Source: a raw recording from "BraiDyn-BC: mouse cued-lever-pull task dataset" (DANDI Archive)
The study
Water-restricted, head-fixed mice learn over 15 sessions to pull a lever with the right forelimb within 1 s of a tone and hold it for a water drop, while the dorsal cortex is imaged. The collection links cortex-wide activity to movement and learning.

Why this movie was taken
It is one excerpt of many, not chosen for what it shows. Male VGluT1-Cre::Ai162 mouse VG1-GC#105, awake, training day 14. GCaMP6s in excitatory neurons reports population calcium, imaged through the intact skull. Olfactory bulbs top, visual cortex bottom, left hemisphere left. Left panel: blue-excited fluorescence, fixed contrast. Right panel: blue minus violet dF/F against each pixel's 25th percentile in this clip, -7.6% (black) to +37.3% (white), brighter = more active; some blood-flow signal remains on vessels. Each frame averages 9 raw frames (about 0.3 s); 0 to 59.4 s; spatial scale not recorded. Tones (0.2 s): rewarded pull at 17.9 s (water 18.4 s); too short a pull at 3.8, 33.1 s; missed at 8.8, 13.4, 24.0, 28.6, 37.6, 42.3, 50.9, 55.7 s. Lever also pulled at 46.1-47.1 and 58.0 s; licks near 4 and 18-19 s, in many bouts from 22.5 to 46 s, and at 58 s.

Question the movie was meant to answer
How does activity across the dorsal cortex relate to tones, lever pulls, licking, reward and body movement?

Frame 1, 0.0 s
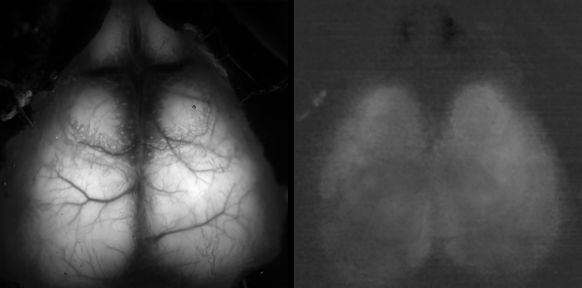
The dorsal cortex of both hemispheres is in a moderately active, awake state before the first tone, with excitatory populations somewhat above their low-activity baseline. GCaMP6s dF/F is raised broadly and almost symmetrically, most in frontal motor cortex and along the lateral margins, where orofacial motor and somatosensory areas probably lie. It is weaker in medial and posterior cortex, including retrosplenial and visual areas. No tone, pull or lick is logged at this moment and the load sensor shows the body almost still, at a tenth of its session average, so a postural shift is unlikely. Internal arousal, whisker or face movement too slight for that sensor, or the tail of earlier activity remain possible.

VGluT1-positive pyramidal neurons admit calcium when they spike, and GCaMP6s reports the summed signal of many cell bodies, dendrites and axons, outlasting the spikes by hundreds of milliseconds. Callosal axons and shared thalamic and neuromodulatory input help couple the hemispheres. The surface vessels branching over the cortex supply this tissue, and their haemoglobin absorbs light, so dF/F along them needs caution.

In other work, a learned pull engages auditory, premotor, motor and forelimb somatosensory cortex, while licking recruits anterolateral motor cortex and movement raises activity widely. After 13 earlier sessions, this thirsty mouse can test whether tones alone, or mainly the actions and reward that follow, drive such patterns.

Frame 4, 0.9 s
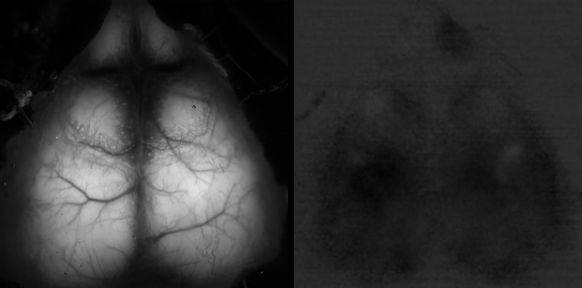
The excitatory population falls quiet across both hemispheres within about a second, and the shutdown is staggered. GCaMP6s drops first in medial and posterior cortex, while paired anterolateral frontal bands, probably motor cortex including orofacial areas, still stand out at 0.6 s before fading by 0.9 s. By then much of the cortex is slightly below its reference level, lowest in left medial parietal cortex, probably trunk or hindlimb somatosensory cortex. A small patch in right lateral parietal cortex, likely somatosensory, outlasts its surroundings.

Pyramidal cells have probably cut their firing together as shared thalamic or arousal drive eased, letting pumps and buffers clear calcium; GCaMP6s unbinds slowly, so spiking likely fell before the signal. The body is almost still on the load sensor, so the brief frontal activity more likely accompanies a small face or whisker movement, or none, than a limb or postural one. The fall fits the earlier suggestion that the opening pattern was the tail of prior activity. Imperfect blood-flow correction may deepen the dip. No task event is logged here, so the swing is spontaneous with respect to the task.

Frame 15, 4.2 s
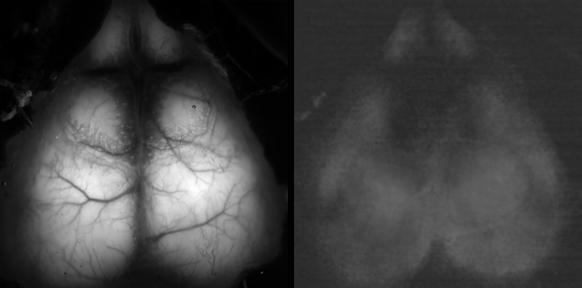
The excitatory network moves from repeated spontaneous bursts into a broad, bilateral activation around the first trial. Before the tone, GCaMP6s rises from 1.2 s in paired lateral parietal patches together with small frontal spots, fades by 2.1 s, then returns by 2.4 s with wider frontal-lateral activity. The paired pattern is clear again at 3.0 s. These are probably whisker somatosensory and motor areas, which excite each other. The load sensor reads a tenth of its average throughout, so body movement does not account for these bursts; whisking, which it would miss, or spontaneous reciprocal excitation could.

By 3.6 s frontal cortex has quietened while posterolateral cortex, mainly on the right, stays active. The tone at 3.8 s brings no rise in frontal or medial parietal cortex in the next frame. At 4.2 s, just as the lever moves (4.1-4.4 s) and the tongue touches the spout, parietal, posterior and lateral cortex rise in both hemispheres, while medial frontal cortex remains low. The olfactory bulbs climb from below to above reference, perhaps with altered sniffing or blood flow.

The timing ties this spread more closely to action than to the tone. It reaches well beyond the left forelimb area controlling the pulling limb, and the load sensor has risen tenfold in these two seconds, so wider body movement or the arousal accompanying it is a good candidate. Pull and licking are too close in time to separate.

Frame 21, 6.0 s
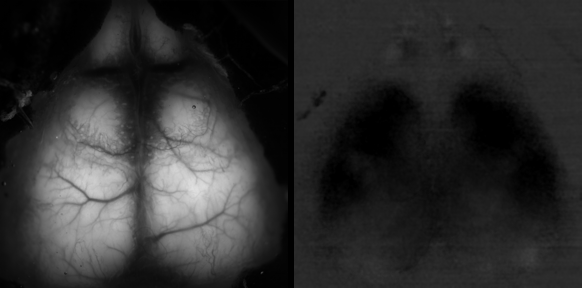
The cortex passes from a bilateral parietal-posterior activation during the short pull into a deep suppression led by frontal cortex. GCaMP6s strengthens to 4.8 s, when the lever moves a second time after its first movement at 4.1-4.4 s, in mirrored oblique bands, probably somatosensory and posterior parietal cortex, with posterior cortex also raised. Paired frontal patches, probably motor cortex, stay low throughout, so excitation is being redistributed rather than rising everywhere. The symmetry fits bilateral body or face movement better than right-forelimb control alone.

From 5.1 s these frontal populations fall first, then lateral cortex, while posterior cortex lingers until about 5.7 s. By 6.0 s anterolateral frontal and lateral parietal cortex reach the display floor, though a medial frontal strip stays nearer reference. Excitatory drive has probably withdrawn as the unrewarded movement ended, perhaps with added local inhibition. Blood-flow correction could exaggerate this trough, but the uncorrected fluorescence falls as well. The olfactory bulbs, brightest near 5.1 s, fade more gradually, suggesting partly separate sniff-related or vascular control.

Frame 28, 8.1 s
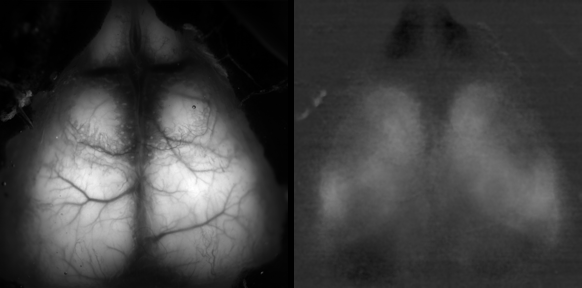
The excitatory network climbs out of its trough and rebuilds a bilateral activation before the 8.8 s tone, so neither that tone nor a logged pull or lick can explain it. At 6.3 s most of the cortex is still suppressed. At 6.9 s a frontal-lateral arc flashes on in both hemispheres, strongest in right lateral parietal cortex, while medial parietal cortex stays at reference. By 7.2 s only paired medial frontal patches, probably secondary motor cortex, and a small right lateral spot remain, and anterolateral cortex has dropped back. The medial frontal patches hold through 7.5 s, activity spreads into oblique frontal-to-parietal bands by 7.8 s, then jumps at 8.1 s in frontal motor and lateral parietal, probably whisker, cortex.

This motor-whisker pairing resembles the pre-tone bursts at 1.5-3.0 s. The load sensor again reads a tenth to a fifth of its average, so posture is an unlikely cause; whisking or spontaneous recurrent excitation could drive it, and anticipation is possible but untested. Left posterior cortex, probably visual, dips as the front rises, so this is not uniform arousal. The olfactory bulbs fall lowest around 7.5-7.8 s during cortical recovery, strengthening the case for partly separate sniff-related or vascular control.

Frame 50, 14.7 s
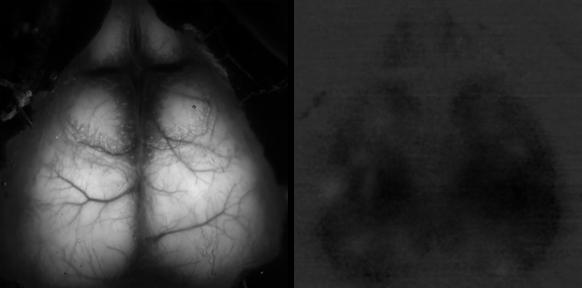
The excitatory network narrows its activation to motor and lateral somatosensory populations, then cycles through quiet, renewed activity and deep suppression, all without a logged pull or lick and with the body almost still on the load sensor. A frontal-lateral burst straddles the missed 8.8 s tone without growing after it, and medial parietal cortex then drops out first. By 10.2 s GCaMP6s stands out in four islands, paired frontal and paired lateral parietal, while medial parietal and posterolateral, probably visual, cortex fall below reference. This strengthens the motor-whisker reading; reciprocal corticocortical and thalamic excitation, perhaps during whisking that the load sensor would miss, could sustain the islands while other areas lose drive.

The frontal-lateral arc widens again by 11.4 s, far from any tone, and is nearly gone at 12.6 s. It is already rising at 13.2 s, in the frame that straddles the missed 13.4 s tone, and peaks at 13.5 s, so part of the rise may have begun before the tone. By 14.7 s most cortex is suppressed, deepest in parietal areas, though residual blood-flow signal may exaggerate the trough. Bursts of this kind evidently do not require a pull or body movement, and neither tone is followed by a distinct, repeatable response.

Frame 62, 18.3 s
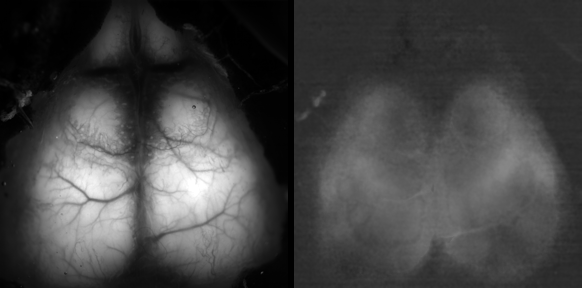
The excitatory network switches from a spontaneous motor-whisker state into a cortex-wide activation during the first rewarded trial. After the trough, paired frontal and lateral parietal populations recover by 15.3 s, form arcs at 15.9 s and shrink to islands at 16.5 s. Posterolateral cortex, probably visual, meanwhile falls below reference, so local drive is redistributed again. By 17.7 s frontal cortex is quiet and only the lateral parietal, probably whisker, islands persist.

At 18.0 s, just after the 17.9 s tone and as the lever starts to move at 18.1 s, the frontal-lateral arc returns first in both hemispheres while medial parietal cortex is still near reference. At 18.3 s GCaMP6s is raised across both hemispheres, strongest in oblique somatosensory-parietal bands, and posterior cortex rebounds. Because the arc precedes water at 18.4 s, reward did not start the sequence; tone, pull and early licking remain inseparable.

The parietal stage resembles the short-pull trial, unlike the missed trials so far, favouring movement with its feedback or arousal; the load sensor jumps from a tenth of its average to about twice it in these two seconds. The right-hand band, ipsilateral to the pulling limb, is at least as strong, which suggests whole-body involvement. Bright vessels indicate residual blood signal.

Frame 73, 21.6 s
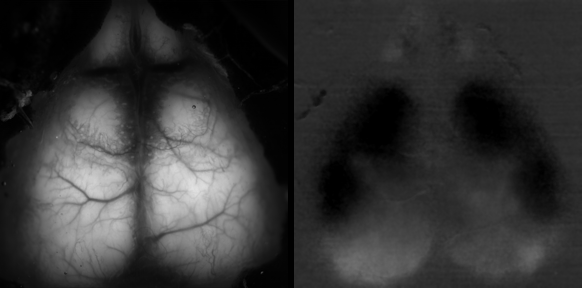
The excitatory network carries the rewarded trial from a cortex-wide surge into sustained parietal activity, then a front-led shutdown. GCaMP6s jumps by 18.9 s, just after water arrives and as the mouse pulls the lever a second time (18.8-19.5 s), then contracts by 19.5 s into paired parietal patches, probably limb and trunk somatosensory cortex. These stay strong to 20.4 s, about a second beyond the logged licks and the second pull; slow indicator decay alone fits this plateau poorly. The load sensor stays near its average after the pull, so continuing body movement or postural adjustment is likely.

Medial frontal and lateral parietal populations, roughly the earlier motor-whisker islands, stay comparatively low, suggesting that a different network is engaged. They drop below reference by 21.0 s and reach the floor by 21.6 s as the parietal patches collapse, while posterior, probably visual, cortex remains raised. The olfactory bulbs brighten late, from 18.9 to 21.0 s, fitting sniffing or blood flow.

This sequence resembles the short-pull trial but is stronger, so the trough needs no missing reward; reward, licking, the longer pulling and vigour could each explain the added strength.

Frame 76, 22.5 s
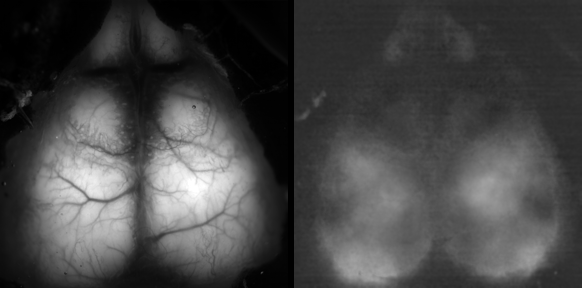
The excitatory network leaves its post-reward trough through parietal cortex, rebuilding the parietal-posterior state without a new tone or logged pull. Suppression persists in frontal and lateral parietal populations at 21.9 s. By 22.2 s GCaMP6s rises in medial parietal cortex, more focally on the right, while those populations are still low. At 22.5 s both parietal territories, probably limb and trunk somatosensory cortex, are strongly active; frontal cortex has only returned near reference, and right lateral parietal cortex lags.

The rise starts just before the lick logged at 22.5 s, so tongue contact probably did not trigger it. Postural or limb movement accompanying the urge to lick could drive somatosensory thalamus and cortex first, and the load sensor is above its average in this period. The pattern therefore does not require a tone, pull or fresh reward, which strengthens the body-movement reading. The olfactory bulbs dip at 21.9 s and rebound by 22.5 s, perhaps with sniffing.

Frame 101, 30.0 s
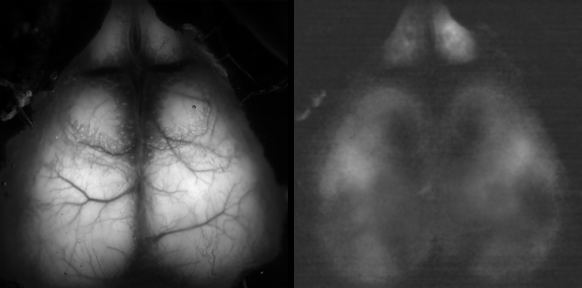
The excitatory network stays engaged through the lick bouts, but its active populations keep changing, so licking does not impose one fixed cortical pattern. By 23.7 s GCaMP6s peaks more laterally, and this persists almost unchanged across the missed 24.0 s tone; at 24.9 s paired lateral somatosensory patches remain strong while frontal and medial cortex are low. These lateral populations can therefore run without their frontal partners; mouth, whisker or forelimb feedback through thalamus could drive them.

From 25.8 s oblique somatosensory-parietal bands surge, peaking at 26.4-26.7 s with weaker frontal and posterior activation. The surge comes about 2 s from either neighbouring tone, without a logged pull or new water, and fills the gap between lick bouts (25.9-26.9 s). The load sensor reads over twice its average at 26-28 s, so a bout of body movement is the best-supported correlate. The surge is already fading before the missed 28.6 s tone; by 30.0 s a weaker frontal-lateral arc returns around low medial frontal patches.

The olfactory bulbs stay strongly raised from 24.9 to 27.6 s, then the left fades while the right persists, so shared sniffing alone is not enough; unequal nasal airflow or blood flow may contribute. The midline spot at 27.6 s lies on a vein junction and is probably vascular.

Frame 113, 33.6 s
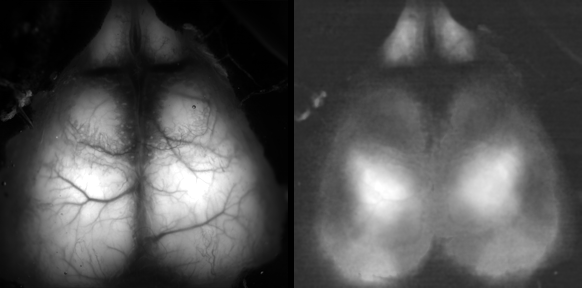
The excitatory network swaps a lateral, probably orofacial-motor and whisker or mouth somatosensory, state for the parietal-posterior state before the second short pull. At 30.6 s GCaMP6s strengthens in paired frontal-lateral arcs, then the frontal parts fade while the lateral somatosensory islands persist to 32.4 s. Medial frontal and parietal cortex stay low, perhaps because licking or whisking feeds mainly face territories.

Both parietal patches, probably limb and trunk somatosensory cortex, begin rising at 32.7 s, ahead of the 33.1 s tone, and climb steeply through 33.0 and 33.3 s to about a third above baseline. Most of the surge is therefore in place before the lever is logged as moving at 33.7 s, and its start precedes the cue. Body movement or preparation for the pull fits better than a purely tone-evoked response or pull feedback, though the tone may have added to the climb. At 33.6 s the patches near their peak in both hemispheres, while frontal and far-lateral cortex rise little; one working forelimb alone explains the symmetry poorly.

The left olfactory bulb brightens again from 31.2 s, so its earlier mismatch with the right was transient.

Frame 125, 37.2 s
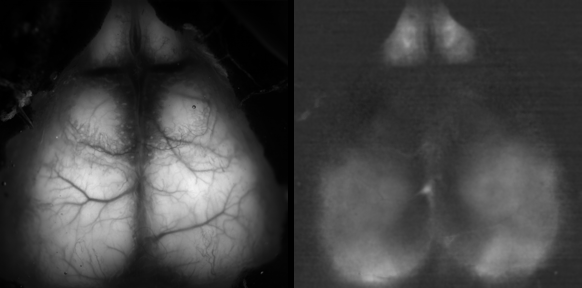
The excitatory network lets the short-pull surge subside by shifting activity outward, from the limb and trunk patches into lateral and posterolateral cortex, rather than crashing into a trough as after the first short pull and the rewarded one. GCaMP6s in both parietal patches holds its peak to 34.2 s and drops by 34.8 s, as lateral cortex fills in. At 35.4 s a second rise is strongest in right lateral parietal and posterolateral cortex, probably whisker and neighbouring sensory areas; the left follows by 36.0 s before both fade.

This lopsided rise is too late to be simple feedback from the pull at 33.7 s. The load sensor reads nearly four times its session average at 34-36 s and stays high to 38 s, during continued licking, so a vigorous body movement with uneven sensory input is a likely cause. It may also help keep lateral cortex moderately active at 37.2 s, while frontal cortex sits near or slightly below reference and retrosplenial cortex is low. A deep trough is therefore not obligatory after a pull. Both olfactory bulbs peak at 34.8-35.1 s, after the parietal patches. The midline vein-junction spot brightens as adjacent cortex dims, supporting its vascular origin.

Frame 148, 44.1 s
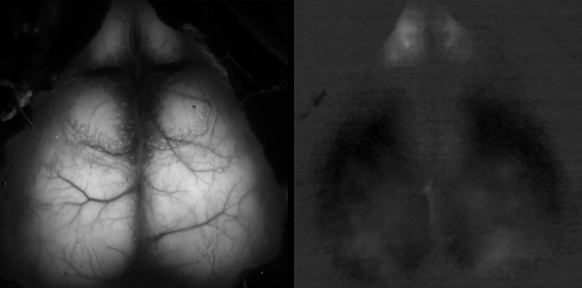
The excitatory network keeps changing through two missed tones without a clear response to either, while posterior cortex partly follows its own course. Broad activity, already subsiding before the 37.6 s tone, has contracted by 38.4 s into paired lateral somatosensory, probably whisker or mouth, islands plus posterolateral patches, probably visual cortex. Lateral activity widens by 39.6 s, mainly on the left, then frontal and lateral populations are suppressed at 40.8 s, yet the visual patches stay raised. Separate thalamic or visual drive could sustain them, so the trough is not a uniform loss of arousal.

GCaMP6s recovers from 41.1 s as a lick bout begins, climbs to 42.0 s, and peaks at 42.3 s in both parietal patches, lateral and posterior cortex, with frontal cortex low. The next missed tone sounds at 42.3 s, so most of this rise came before it, and by 42.9 s activity is already easing. The pattern resembles the pull trials but needs no logged pull, and the tone cannot have started it. The load sensor reads over twice its average at 42-44 s, so body movement during the lick bout is the likelier driver. By 44.1 s a front-lateral trough has returned without a logged pull or fresh reward, suggesting a common aftermath of strong activation, possibly deepened by residual blood signal.

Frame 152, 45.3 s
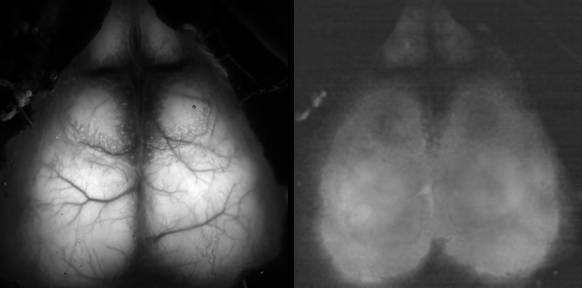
The excitatory network climbs from its front-lateral trough to a cortex-wide activation in about a second, spreading from medial and posterior cortex outward. The trough first extends into parietal and lateral cortex at 44.4 s. Paired anterolateral frontal patches briefly rise then. No licks are logged between 43.3 and 45.1 s, so spout contact does not explain this flicker; jaw or tongue movement without contact is possible, and a one-frame change is weak evidence.

By 44.7 s GCaMP6s is recovering in medial frontal and posterior cortex while front-lateral populations are at the display floor. Medial, parietal and posterior cortex follow by 45.0 s, as licking restarts, and by 45.3 s all territories are raised, most in left lateral parietal, probably somatosensory, cortex; frontal patches stay weaker.

This surge comes nearly 3 s after the last tone and 0.8 s before the logged lever movement, so neither a fresh cue nor pull feedback explains it. Licking restarts too late for the first recovery at 44.7 s but could add to what follows. Postural movement, arousal or preparation could also contribute, and the left bias could reflect the right limb getting ready. The olfactory bulbs dim meanwhile, again partly independent.

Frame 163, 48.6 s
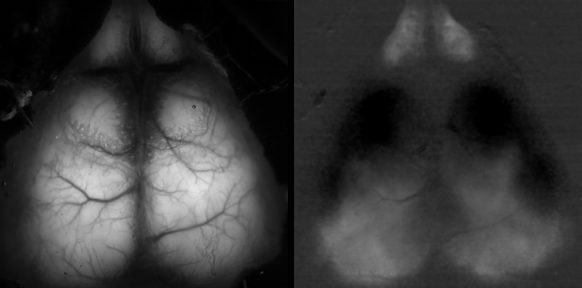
The excitatory network now carries an uncued, unrewarded lever pull through a parietal-posterior surge, a plateau and a front-led shutdown, the later stages seen on the rewarded trial. Neither a tone nor water is therefore needed for this pattern.

GCaMP6s leaps in left parietal cortex, probably limb somatosensory and adjoining motor cortex opposite the pulling forelimb, at 45.6 s, about half a second before the lever is first logged at 46.1 s. By 45.9 s the left patch and left posterior, probably visual, cortex pass a third above baseline, well ahead of the right; a brief right lateral spot, perhaps whisker or face cortex, rises too. Feedback from the logged pull cannot have started this, though licking (45.1-46.0 s) and other body movement could contribute; the left lead fits right-limb preparation or early movement. In other work limb cortex carried the most information about self-initiated right-paw lever pulls before they began (PMC9671502). The right parietal patch strengthens by 46.5 s, perhaps through bracing or callosal input, and the load sensor reads nearly four times its average at 46-48 s.

After the last lever movement at 47.1 s the left advantage shrinks and parietal activity wanes. By 48.6 s frontal and far-lateral populations are near the display floor while posterior cortex stays raised. Drive has probably withdrawn, with residual blood signal possibly deepening the trough. The left olfactory bulb brightens before the right, again suggesting unequal airflow or blood flow.

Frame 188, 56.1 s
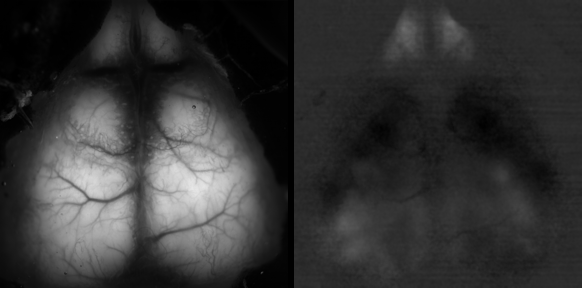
The excitatory network leaves the lever-pull aftermath for a weaker frontal-lateral state, and two missed tones pass without a strong parietal-posterior surge. By 49.8 s frontal populations are back near reference while suppression has shifted into paired lateral parietal, probably somatosensory, cortex. Posterolateral, probably visual, patches stay slightly raised, so territories recover on separate schedules.

At 51.0 s GCaMP6s jumps in both frontal arcs, in the first frame wholly after the 50.9 s tone, so a tone contribution cannot be excluded. A similar but weaker frontal flash at 50.1 s preceded any tone, however, so the jump need not be evoked. A modest right parietal patch, probably trunk or limb cortex, outlasts the arcs to 51.6 s. The frontal activity returns at 52.5 and 53.7 s and narrows to anterolateral strips by 54.9 s, perhaps orofacial motor and adjoining sensory cortex. No licks are logged and the load sensor has fallen to a tenth to a third of its average, so this state requires neither licking nor body movement; whisking or jaw movement could drive it.

A brief left-weighted posterolateral rise at 55.5 s is under way around the 55.7 s tone. At 56.1 s, 0.4 s after that tone, frontal and lateral populations are below reference, with only weak posterolateral activity. In this still mouse neither tone drives the parietal-posterior surge, which favours movement over the tone alone as its source.

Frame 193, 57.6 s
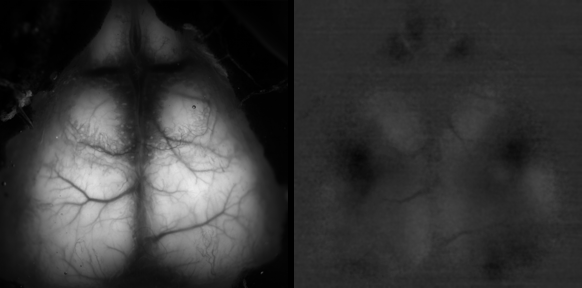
The excitatory network sinks through a second, wider trough after the missed tone, then begins recovering along the midline just before the uncued pull logged at 58.0 s. Suppression spreads into posterior cortex by 56.4 s. By 57.3 s nearly all cortex is below reference, deepest in paired lateral parietal, probably somatosensory, populations. The load sensor reads a tenth of its average at 56-58 s, so withdrawn sensory drive or low arousal during stillness fits, though residual blood signal may deepen the dip.

GCaMP6s rises briefly in mirrored anterolateral frontal bands at 56.7 s. This resembles the weak event at 44.4 s; no lick is logged at either moment, so jaw or tongue movement without spout contact is one possible cause.

By 57.6 s medial frontal, probably secondary motor, and retrosplenial populations are modestly raised, with a right far-lateral patch, while lateral parietal cortex stays low. This medial-first order preceded the 46.1 s pull and could reflect preparation, but a similar medial frontal activation at 7.2-7.5 s had no logged pull. The olfactory bulbs decline throughout, again partly independently.

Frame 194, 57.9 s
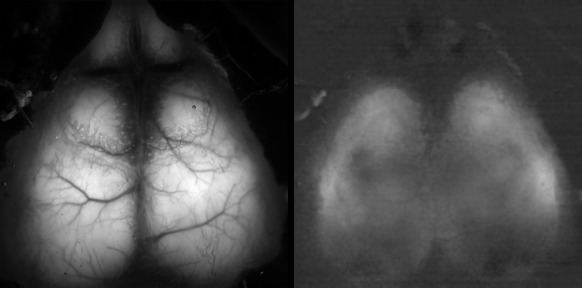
The excitatory network leaps from its trough into a bilateral frontal-lateral activation within about 0.3 s, around the uncued pull and licks logged near 58.0 s. GCaMP6s rises in mirrored arcs from frontal motor cortex to far-lateral, probably face or mouth somatosensory, cortex. It peaks on the right, where a lateral patch was already raised at 57.6 s. The suppressed lateral parietal populations recover but stay weaker than the arcs, and posterior cortex rises little.

This onset differs from the 46.1 s pull, when left parietal cortex led, but resembles the briefer, weaker arc at 18.0 s that opened the rewarded pull, so a lever pull does not fix which territory activates first. Orofacial movement coupled to licking could recruit motor cortex and return sensory input through thalamus, with reciprocal corticocortical excitation spreading the rise. Because this frame straddles the logged movement onset, preparation and feedback cannot be separated. Tissue at the skull margin brightens too, so slight motion may contribute, but it would not readily create the mirrored arcs.

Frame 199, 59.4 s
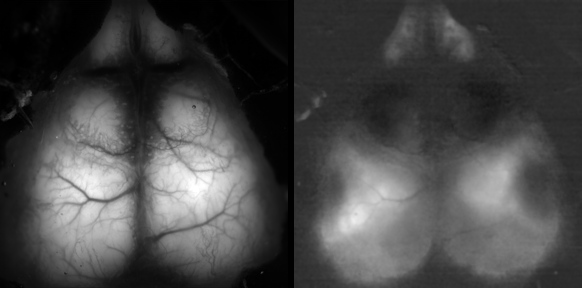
The excitatory network hands activity from the frontal-lateral arcs to the parietal-posterior state seen around the earlier pulls, so the different onset converges on a familiar sequence. By 58.2 s, while the lever and tongue are still moving, GCaMP6s is already strong in both parietal territories, probably limb and trunk somatosensory cortex, beside the lateral arcs; the patches dominate by 58.5-58.8 s and posterior cortex joins. Sensory feedback from the limb and body, arriving through thalamus after face-motor activation, would fit this order. State-dependent thalamic drive could too, since movement-related firing in secondary somatosensory thalamus survives facial paralysis (PMC8660016).

Left posterolateral cortex, which was also active at the 46.1 s pull, then grows into the brightest focus by 59.4 s, about a second after the logged lever movement ended. Continuing movement or visual and whisker input could drive it. Frontal populations edge just below reference, and the right far-lateral cortex that had peaked first falls back close to it, while parietal patches persist, so a front-led quietening is starting. With no tone or water logged here and the load sensor rising from a tenth to one and a half times its average, body movement remains the best common correlate. The olfactory bulbs brighten late, as after earlier pulls.

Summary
Pyramidal neurons across the dorsal cortex act as a coupled but shifting network: thalamic, callosal and neuromodulatory inputs can recruit mirrored territories together, and GCaMP6s reports their summed spiking with a lag. Here the network moved mainly among three states. A frontal-lateral state, probably motor with whisker or mouth somatosensory cortex, appeared in a nearly still mouse without logged actions (8.1-10.2, 15.9, 51.0 s), during licking (30.0-32.4 s), and briefly at the start of two pulls (18.0, 57.9 s). A parietal-posterior state, probably limb, trunk and visual cortex, accompanied both short pulls (4.2-4.8, 33.0-34.2 s), the rewarded pull (18.3-20.4 s) and the uncued pulls (45.6-48.0, 58.2-59.4 s). It also arose without a logged pull (22.5, 26.4, 42.3 s). Front-led troughs often came next (6.0, 21.6, 48.6 s), probably from withdrawn excitation, perhaps deepened by residual blood signal. After the 33.7 s pull, activity instead moved laterally during vigorous body movement. The deep trough at 14.7 s needed no pull, and the movie ended as frontal cortex was quietening again. Area names are estimates, since no sensory map was made here.

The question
The movie answers partly. Body movement was the closest correlate: over thirty 2 s periods the load sensor tracked the medial parietal patches (rank correlation 0.93), which averaged about 15% above baseline when the mouse moved and about zero when it was still. Frontal cortex averaged about 3% in both. In a resting session of this mouse, without tones or water, the parietal patches followed movement too (0.82). All five lever pulls came with parietal-posterior activation, but it preceded the logged lever movement at 33.7 and 46.1 s, so pull feedback alone did not start it. Tones alone gave no repeatable cortical response over eight misses; the frontal jump at 51.0 s is the best single candidate, and the 42.3 s peak was already building before its tone. Licking accompanied both lateral (24.9, 32.4 s) and parietal (42.3 s) states, and a parietal surge at 26.4 s fell in a gap between licks. Reward cannot be isolated from one trial: the 18.9 s surge was strong, but uncued, unrewarded pulls gave similar sequences. Movement, arousal and preparation overlap, face movement was not recorded here, and causes remain untested.

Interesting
1. Posterior, probably visual, cortex stayed active while frontal cortex was suppressed (40.8, 48.6 s), as also happened after movement in this mouse's resting session. Visual, postural or arousal drive could sustain it, or inhibition could be regional. I am confident of the split in signal, unsure of its cause. Record face video and pupil in darkness, and image inhibitory neurons.

2. Pulls began differently: left parietal cortex led from 45.6 s, half a second before the lever moved, whereas frontal-lateral arcs opened the pulls at 18.0 and 57.9 s, before all reached parietal-posterior activity. Limb-led and mouth-led actions may share later movement-related drive. Confidence is low with so few events. Align many pulls to limb and jaw kinematics, then silence each starting area.

3. Olfactory bulb signal rose with body movement, lagging the parietal patches by roughly 0.3-0.9 s, and sometimes differed between sides (right stronger at 30.0 s, left at 46.5 s). In awake mice the output cells of the bulb follow sniffing (PMC3610170); sniffing, unequal nasal airflow or blood flow could explain this. The mismatch is clear, its neural origin uncertain. Measure airflow in each nostril and repeat with a calcium-insensitive fluorophore.

